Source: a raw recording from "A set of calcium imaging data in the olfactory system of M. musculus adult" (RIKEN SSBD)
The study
In vivo two-photon GCaMP imaging of the adult mouse olfactory system, from sensory neurons to mitral/tufted cells. It compares activity during nasal airflow and during odors at several dilutions.

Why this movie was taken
It is one trial of a concentration series that also has guaiacol 1:900 and 1:2700, acetophenone and blank trials. The mouse is alive and tracheotomized, with artificial sniffing, one cycle per 0.6 s (inferred). GCaMP3 (brighter when calcium rises) is imaged in the olfactory bulb, in mitral/tufted cells (dendrites in glomeruli, inferred). Odor and dilution are inferred from the file label. Stimulus times are not recorded; onset at about 55 s is inferred from signal timing in sampled trials of the series, and offset is not given. Both panels show the same 505 x 24 µm strip (0.66 µm per pixel, enlarged 3x). Top: lightly smoothed fluorescence. Bottom: dF/F against the 48-53 s mean, 4 µm blur: black no change, red +30%, yellow +80%, white +150% or more, blue -25%, cyan -50%. 198 frames, 0.111 s apart, each the mean of 3 scans, cover 48.0-69.8 s of a 73 s recording. Motion and bleaching are uncorrected, and detector offset is not subtracted. The trial was not chosen for its content.

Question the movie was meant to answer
Does fluorescence along the strip change around the inferred odor time, and if so where, when and in which direction?

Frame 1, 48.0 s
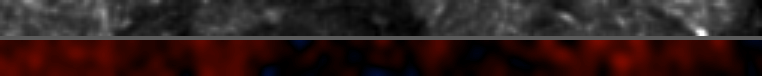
The strip probably crosses several glomeruli of the olfactory bulb, where the apical dendrites of mitral and tufted cells branch into dense tufts. Each glomerulus collects axons from sensory neurons that share one odorant receptor. The axons release glutamate onto the tufts, periglomerular and short-axon cells adjust that drive, and the mitral/tufted cells carry the result to the cortex. GCaMP3 reports calcium entering the dendrites through synaptic input and spiking, so it follows activity with a lag of tenths of a second and shows inhibition only where resting calcium can fall.

Artificial sniffing draws air through the nose every 0.6 s. In other work, airflow alone drives mechanosensitive sensory neurons and gives many mitral/tufted cells a sniff rhythm. The trial asks how an odor, inferred to arrive near 55 s, changes that ongoing activity.

At 48.0 s the dendrites are in their pre-odor state. Textured, brighter stretches, likely dendritic neuropil, alternate with dim ones that may be gaps between glomeruli or weakly labelled tissue. Most bright stretches sit modestly above their baseline mean, while the dim middle stays near zero. This could be one phase of the airflow rhythm, but slow drift, bleaching or brain movement would look the same in a single frame.

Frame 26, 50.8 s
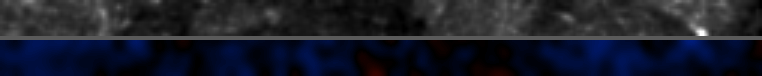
The mitral/tufted dendrites are following the airflow rhythm, with calcium rising and falling in step and no lasting change before the odor. GCaMP3 fluorescence in the two flanking bright stretches peaks at about 48.0, 48.6, 49.1, 49.8 and 50.3 s, each time 5-10% above its mean, and falls by a similar amount in between. The 0.6 s spacing matches the inferred sniff, as expected if each puff briefly drives sensory input that then decays. In other work, sensory axons and mitral/tufted cells both lock to the sniff without any odor [PMC7378796].

The repeated recovery makes bleaching or slow drift, which I raised earlier, an unlikely cause of the raised signal at 48.0 s. Tissue landmarks stay within about 0.2 µm, so sideways movement is negligible, but small shifts in depth could still mimic the rhythm. The dim middle carries only a 2-3% ripple, either because few active labelled dendrites lie there or because the uncorrected detector offset shrinks its dF/F.

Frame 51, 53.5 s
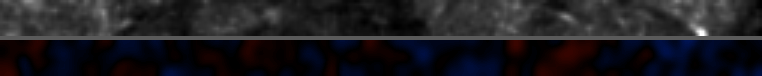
The mitral/tufted dendrites are still cycling around their baseline, and nothing yet suggests an odor response, as expected before the inferred onset. GCaMP3 signal in the flanking bright stretches peaks at about 51.0, 51.6, 52.1, 52.8 and 53.3 s, mostly 5-10% above its mean, with a trough of similar depth after each peak; 53.5 s falls on the decline from the last one. No cycle is skipped and neither the level nor the size of the swings drifts, so each puff probably recruits the same modest input.

This strengthens the airflow interpretation. A tracheotomized mouse breathes independently of its nasal airflow, so breathing movements need not share this phase, though depth shifts remain possible. The leftmost stretch leads the far right by only about 0.04 s on average, so before the odor these glomeruli share nearly the same sniff timing.

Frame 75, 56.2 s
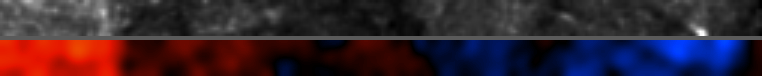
The mitral/tufted dendrites leave their shared airflow rhythm and split into suppressed and excited territories, probably the first odor response, close to the inferred onset. GCaMP3 signal still shows sniff peaks near 54.0, 54.6 and 55.2 s. Suppression appears first: the right half misses its next peak, and the far right sinks from just above baseline at 55.3 s to about 20% below by 56.1 s. The leftmost bright stretch keeps cycling within 10% of baseline until it jumps from about 5% to 30% between 56.1 and 56.2 s.

The rise ends sharply at the bright stretch's edge and spans about 80 µm, as expected if one glomerulus's receptors bind guaiacol; a no-odor trial of the series lacks it and weaker guaiacol evokes less. The far-right suppression is less specific, because the no-odor trial shows it too, somewhat later. Short-axon cells, which release GABA across glomeruli [PMC7304284], could suppress dendrites that airflow had kept active, but a change in airflow or weaker sensory drive would also do. Landmarks hold position, and the sharp edge makes tilt a poor explanation.

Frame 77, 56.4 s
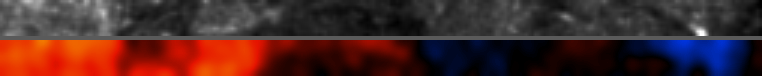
A second group of mitral/tufted dendrites joins the excitation within the same sniff, so the odor is probably acting on separate glomeruli with slightly different timing. GCaMP3 signal in the leftmost stretch peaks near 45% at 56.3 s and has started to fall, to about 40%, by 56.4 s. A patch about 50 µm wide, beyond a less active gap, goes from roughly 10% to 35% over the same 0.2 s and is still rising. Its own sharp edge suggests a second glomerulus. The two rose together before the odor, so the delay is new; weaker receptor drive or local inhibition could cause it. A no-odor trial of the series shows a smaller, later rise in this same patch, so guaiacol may account for only part of its recruitment.

The rise coincides with the earlier high sniff phase but exceeds the airflow peaks, so the excitation probably adds to a sniff-timed input. Much of the right half recovers toward baseline at this phase, while the far right stays 15-20% down, as local inhibition or lost sensory drive would predict.

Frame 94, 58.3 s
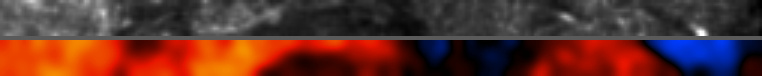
The mitral/tufted dendrites now hold a sustained response that still pulses with every sniff. GCaMP3 signal in the leftmost stretch peaks near 60-65% at 56.9, 57.5 and 58.1 s and drops to about 25-40% between peaks. The second patch swings between roughly 25-30% and 45-50%, high at 57.1, 57.6 and 58.3 s, about 0.2 s after the leftmost peaks. Sensory drive probably lapses between puffs in both, while calcium and the slow indicator have no time to return to baseline.

A third territory, about 80 µm wide and bordering the far right, keeps the same rhythm, but its peaks grow from near baseline to over 20%: slow recruitment, or waning inhibition.

The far right stays about 15-20% down through both phases, with its airflow ripple roughly halved, so suppression persists beside growing excitation. That contrast makes tissue movement unlikely and favors local inhibition or lost sensory drive. A no-odor trial of the series reaches a similar depth there, so this suppression need not be caused by guaiacol.

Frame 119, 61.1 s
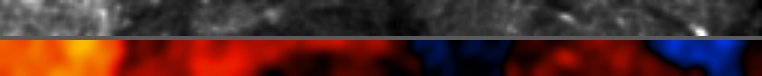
The odor response is holding, but the leftmost mitral/tufted dendrites are slowly weakening while they keep an earlier sniff phase than their neighbours. Their GCaMP3 peaks shrink from about 65% at 58.6 s to 50% at 61.0 s, with troughs near 30-35% in every cycle. The second patch peaks about 0.2 s later, at 58.8, 59.4, 60.1 and 60.7 s, reaching 40-50%. Stronger receptor drive would bring a glomerulus to threshold sooner in each puff, though local inhibition delaying the neighbours could also set this lag. The shrinking peaks suggest adaptation, in the sensory neurons or at their synapses; in other work mitral cells adapt to continuous odor [PMC5719977].

The third territory follows the second patch, and its peaks creep up from about 22% to 27%, so its recruitment is slow but unfinished. The far right stays suppressed by about 15-25%, with a faint airflow ripple.

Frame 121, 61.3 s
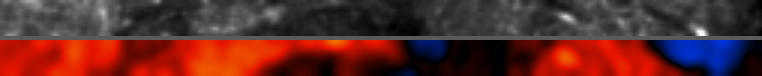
The odor-driven mitral/tufted groups hand over activity within a single sniff: the leftmost dendrites are past their peak while their neighbours are still climbing. Their GCaMP3 signal falls steadily from about 45-50% to 30% in 0.2 s, as the second patch rises from roughly 30% to 40% and the third territory from about 15% to nearly 30%. This directly shows the phase lag seen across separate cycles. Opposite changes with landmarks in place also argue against a shared brightness change or tissue movement. Earlier receptor drive on the left is a good explanation for the order: the same lead is shorter with weaker guaiacol and absent in a no-odor trial of the series. Lateral inhibition that grows with odor strength could do the same by delaying the neighbours.

In the third territory, a compact bright structure about 7 µm long, perhaps a dendrite or small cell body, rises to about 45%, more than the surrounding neuropil. The far right stays about 15-20% down through the others' rise, consistent with persistent inhibition or lost drive.

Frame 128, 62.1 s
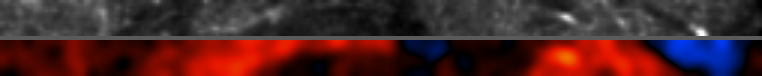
The leftmost mitral/tufted dendrites pass through one more weakened sniff peak and fall back almost to baseline, so their odor drive is probably ending. Their GCaMP3 signal dips to about 23% at 61.4 s, peaks near 48% at 61.6 s and drops to roughly 10% by 62.1 s, far below any trough since the response was established. The smaller recent peaks fit adaptation, but this last drop is steeper. In an acetophenone trial of the series, much larger responses collapse over the same second, so removal of odor from the nose is the likelier cause here.

The second patch and third territory bottom out at 61.5-61.6 s and peak around 61.8-61.9 s, again 0.2-0.3 s after the leftmost group. The third territory is not weakening, and its compact structure reaches about 55%. If odor is leaving, lingering odor, slow calcium clearance or release from inhibition must be holding these groups up.

The far right is most suppressed near 61.5 s and eases at 61.7-61.8 s, close to its pre-odor airflow phase. A small residual airflow input explains this most simply, though delayed inhibition from neighbours could contribute.

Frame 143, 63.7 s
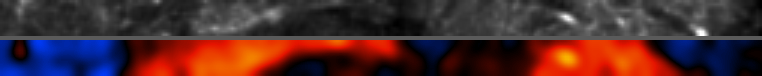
The leftmost mitral/tufted dendrites sink from excitation into suppression, while their neighbours gain excitation. Their GCaMP3 signal passes from about 10% above baseline at 62.1 s to just below it by 62.3 s, then drifts to 10-15% down, with only a shallow sniff ripple left. The drop fills the same sharply bounded, roughly 80 µm territory excited first, so one glomerulus has probably lost its odor input or come under local inhibition. One thin process inside stays near baseline; it may belong to another cell or hold residual calcium.

The second patch climbs to about 50% at 62.4 s and the third territory to nearly 40%, with its compact structure at 60-70%. Both still dip and recover every 0.6 s, so airflow continues, and what has risen is the level beneath the rhythm. The same exchange, the leftmost group falling as the others rise, occurs near this time with both weaker guaiacol doses but not in the no-odor trial. Odor removal that silences the first glomerulus and frees its neighbours from inhibition could produce it. Lingering odor or recurrent dendritic excitation could help sustain them.

The far right eases to about 5-15% down, perhaps as inhibition lifts.

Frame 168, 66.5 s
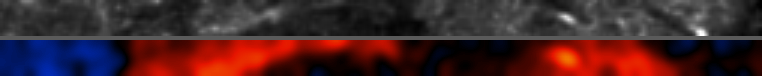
The mitral/tufted dendrites look to be relaxing from the odor response rather than switching off: excitation decays slowly, while suppression on the left deepens and then levels off. In the leftmost territory GCaMP3 signal slides from about 10-15% below baseline to a steady band by 65 s, about 20% down in each sniff trough and 11-14% down at each peak. The value near 11% at 66.5 s is one of those peaks, so the suppression is not yet lifting. The thin process there falls below baseline by 64.6 s and then joins the suppression, so it was probably carrying residual calcium from the same glomerulus.

The second patch is high at 64.2, 64.8, 65.4 and 66.0 s and lower between, on the 0.6 s sniff. Airflow therefore continues, and odor removal remains the simplest reason for the change of state.

The third territory's sniff peaks fade from nearly 40% to about 30%, its compact structure from about 65-70% near 65.0 s to about 50%. Slow clearance of odor or calcium, or adaptation, could explain this. The far right swings with the sniff, its troughs easing from 15-20% down and its peaks reaching near baseline, perhaps as inhibition lifts.

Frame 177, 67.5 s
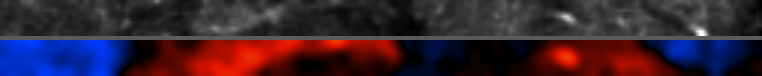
The mitral/tufted dendrites all follow one airflow rhythm, but each territory carries it at a different calcium level. In the leftmost glomerulus, GCaMP3 signal is about 11-13% below baseline at 66.5-66.6 s and 67.1-67.3 s, but 20% down at 66.8 and 67.5 s. The far right goes from near baseline to about 10-15% down close to the same moments, and the second patch swings between roughly 25% and 40%. Folded on 0.6 s, the highs and lows of the leftmost glomerulus and the far right lie close to the pre-odor sniff phases, so airflow probably still drives these cells while odor after-effects set their levels.

The leftmost group's lead over the second patch has shrunk to about 0.1 s, half its value during strong excitation, as expected if strong odor drive had advanced it or had delayed its neighbours. Depth movement could contribute to so shared a rhythm, but at 66.7-66.8 s the third territory's compact structure peaks above 60% while the left falls, so movement is not a full explanation.

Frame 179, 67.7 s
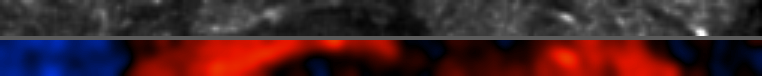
The mitral/tufted dendrites are being driven together by what is probably the next puff of air, with the after-odor levels still in place beneath it. Within 0.2 s, GCaMP3 signal in the leftmost glomerulus recovers from about 20% below baseline to 11% below, the far right rises from about 13% down to near baseline, and the weakly responsive middle goes from about zero to just above it. This is one inferred 0.6 s cycle after the high at 67.1-67.3 s, so the suppressed glomerulus probably still receives sniff-timed input, offset by lingering inhibition or reduced drive.

The left is already rising at 67.6 s, while the second patch dips slightly before recovering to about 30%, in keeping with a surviving lead of about 0.1 s on the left.

The third territory's neuropil rises from about 16% to 24%, yet its compact structure stays near 35%. It may belong to a cell with its own, later timing. Its failure to brighten with its surroundings argues against a simple focus shift, though a small structure can move out of focus on its own.

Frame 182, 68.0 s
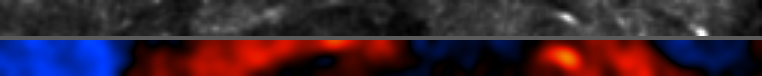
The mitral/tufted dendrites come off the shared sniff peak in sequence, with the suppressed glomerulus leading. In the leftmost group, GCaMP3 signal holds about 11-12% below baseline until 67.8 s, then sinks to 20% below by 68.0 s. The second patch stays near 34% through 67.9 s before dropping to about 22%, and the middle and far right drop mainly at the last step. This fits the expected trough after the 67.5 s low and supports a surviving lead of roughly 0.1 s on the left, where input may lapse sooner or local inhibition act faster.

The third territory's neuropil eases to about 20%, while its compact structure climbs from about 35% to nearly 50%. Its recent highs, near 64.9, 65.4, 66.2, 66.8, 67.4 and 68.0 s, are spaced by the sniff, so it is probably sniff-locked but late, by about 0.15 s relative to the leftmost group. In other work, mitral cells tend to respond later than superficial tufted cells, with broad overlap [PMC6597857], so this could be a mitral dendrite. A small structure moving into focus as neuropil moves out remains possible.

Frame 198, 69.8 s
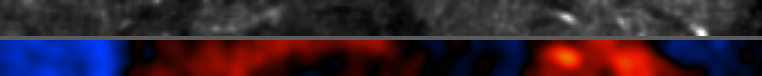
The mitral/tufted dendrites end the recording still following the airflow, with the after-effects unresolved. In the leftmost glomerulus, GCaMP3 signal is about 11-14% below baseline at 68.4, 68.9 and 69.5 s, but about 16-20% down at 68.6, 69.2 and 69.8 s. The far right alternates similarly, between near baseline and 10-15% down, and both match the inferred 0.6 s sniff. The left's suppression therefore shows no clear recovery, as expected if local inhibition, or reduced sensory drive, outlasts the excitation that preceded it.

The second patch still swings with the sniff while its peaks ease from about 31% to 27%, so its residual excitation is probably draining as odor or calcium clears. The third territory does not share this fade: its neuropil returns to nearly 30%, and a neighbouring part approaches 40%, at 69.7-69.8 s.

Its compact structure peaks at about 68.4, 69.1 and 69.7 s, one sniff apart and later than the leftmost group, which supports late sniff-locking. Responses to acetophenone in the same series end near 61-62 s, so these levels are more likely after-effects than continuing odor delivery, but this trial carries no record of the offset.

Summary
Sensory axons sharing one receptor converge on a glomerulus, where they excite mitral/tufted dendrites while local interneurons restrain them. GCaMP3 shows the resulting calcium, delayed by tenths of a second. From 48 to about 55 s the dendrites fluctuated together within about 10% of baseline, once per inferred 0.6 s sniff, as expected if airflow alone drives them. From 55.4 s they separated. The far right was suppressed first, to about 20% below baseline by 56.1 s. One sharply bounded territory, probably a glomerulus, then became excited, a second followed within the same sniff, and a third, next to the far right, built up over later sniffs. Excitation kept its sniff rhythm throughout, reaching about 65% in the first glomerulus near 58 s. That glomerulus weakened slowly, collapsed after 61.6 s, crossed baseline near 62.3 s and settled about 15% below it by 65 s, while the second and third gained excitation. At 69.8 s these levels had not reset, although airflow still modulated them. Local inhibition could explain both suppressions, but so could reduced sensory drive.

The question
Yes, fluorescence changes near the inferred odor time, and its direction depends on the territory. The 48.0 s frame shows the modest pre-odor state. At 56.4 s the first two territories are up about 35-40% and the far right is down almost 20%. At 61.3 s the third has joined the excitation. At 67.5 and 69.8 s the first is suppressed while the second and third stay raised.

Other trials of the series show which parts are guaiacol. The first territory's excitation grows with concentration (57-61 s means of about 11, 39 and 47% from 1:2700 to 1:300) and is absent in the no-odor trial; the third behaves similarly. The second territory also rises without odor, to about half as much, and the far right is suppressed without odor to nearly the same depth. Those two changes may therefore come partly from a flow change, solvent or residual odor. Onset was itself inferred from signals. Offset is unrecorded, but large acetophenone responses end near 61-62 s, matching the first glomerulus's collapse. Depth movement is uncorrected, though opposite changes beside landmarks stable to about 0.2 µm make it a poor sole cause.

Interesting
1. The first glomerulus falls from its last excited peak (61.6 s) through baseline (about 62.3 s) as its neighbours rise by 10-15%. Both weaker guaiacol trials repeat this exchange and the no-odor trial does not. Odor removal could silence the strongly driven glomerulus and free its neighbours from inhibition; lingering odor or calcium could also hold them up. The exchange is fairly certain, its cause is not. Record odor concentration at the nose, image sensory axon terminals and block GABA receptors.

2. During excitation, that glomerulus peaks about 0.2 s before its neighbours, as at 61.3 s, although all peaked nearly together before the odor. The lead over the second shrinks with dilution, to about 0.16 s at 1:900 and 0.12 s at 1:2700, and is absent without odor. Stronger receptor drive bringing it to threshold sooner, or inhibition delaying its neighbours, could make timing carry odor strength. Confidence is fairly good for the lag and low for its mechanism, since each dose is one trial. Repeat with faster imaging and a recorded sniff signal.

3. A compact structure, about 7 µm long, in the third territory rises more than its surrounding neuropil, to about 65-70% near 63-65 s. It follows each sniff about 0.15 s after the first glomerulus late in the recording, so it can brighten while the neuropil fades (67.7-68.0 s). It may be a dendrite or small cell body with its own timing. Confidence is low because focus shifts could contribute. Test with volumetric imaging, a calcium-independent reference dye and cell-type labels.

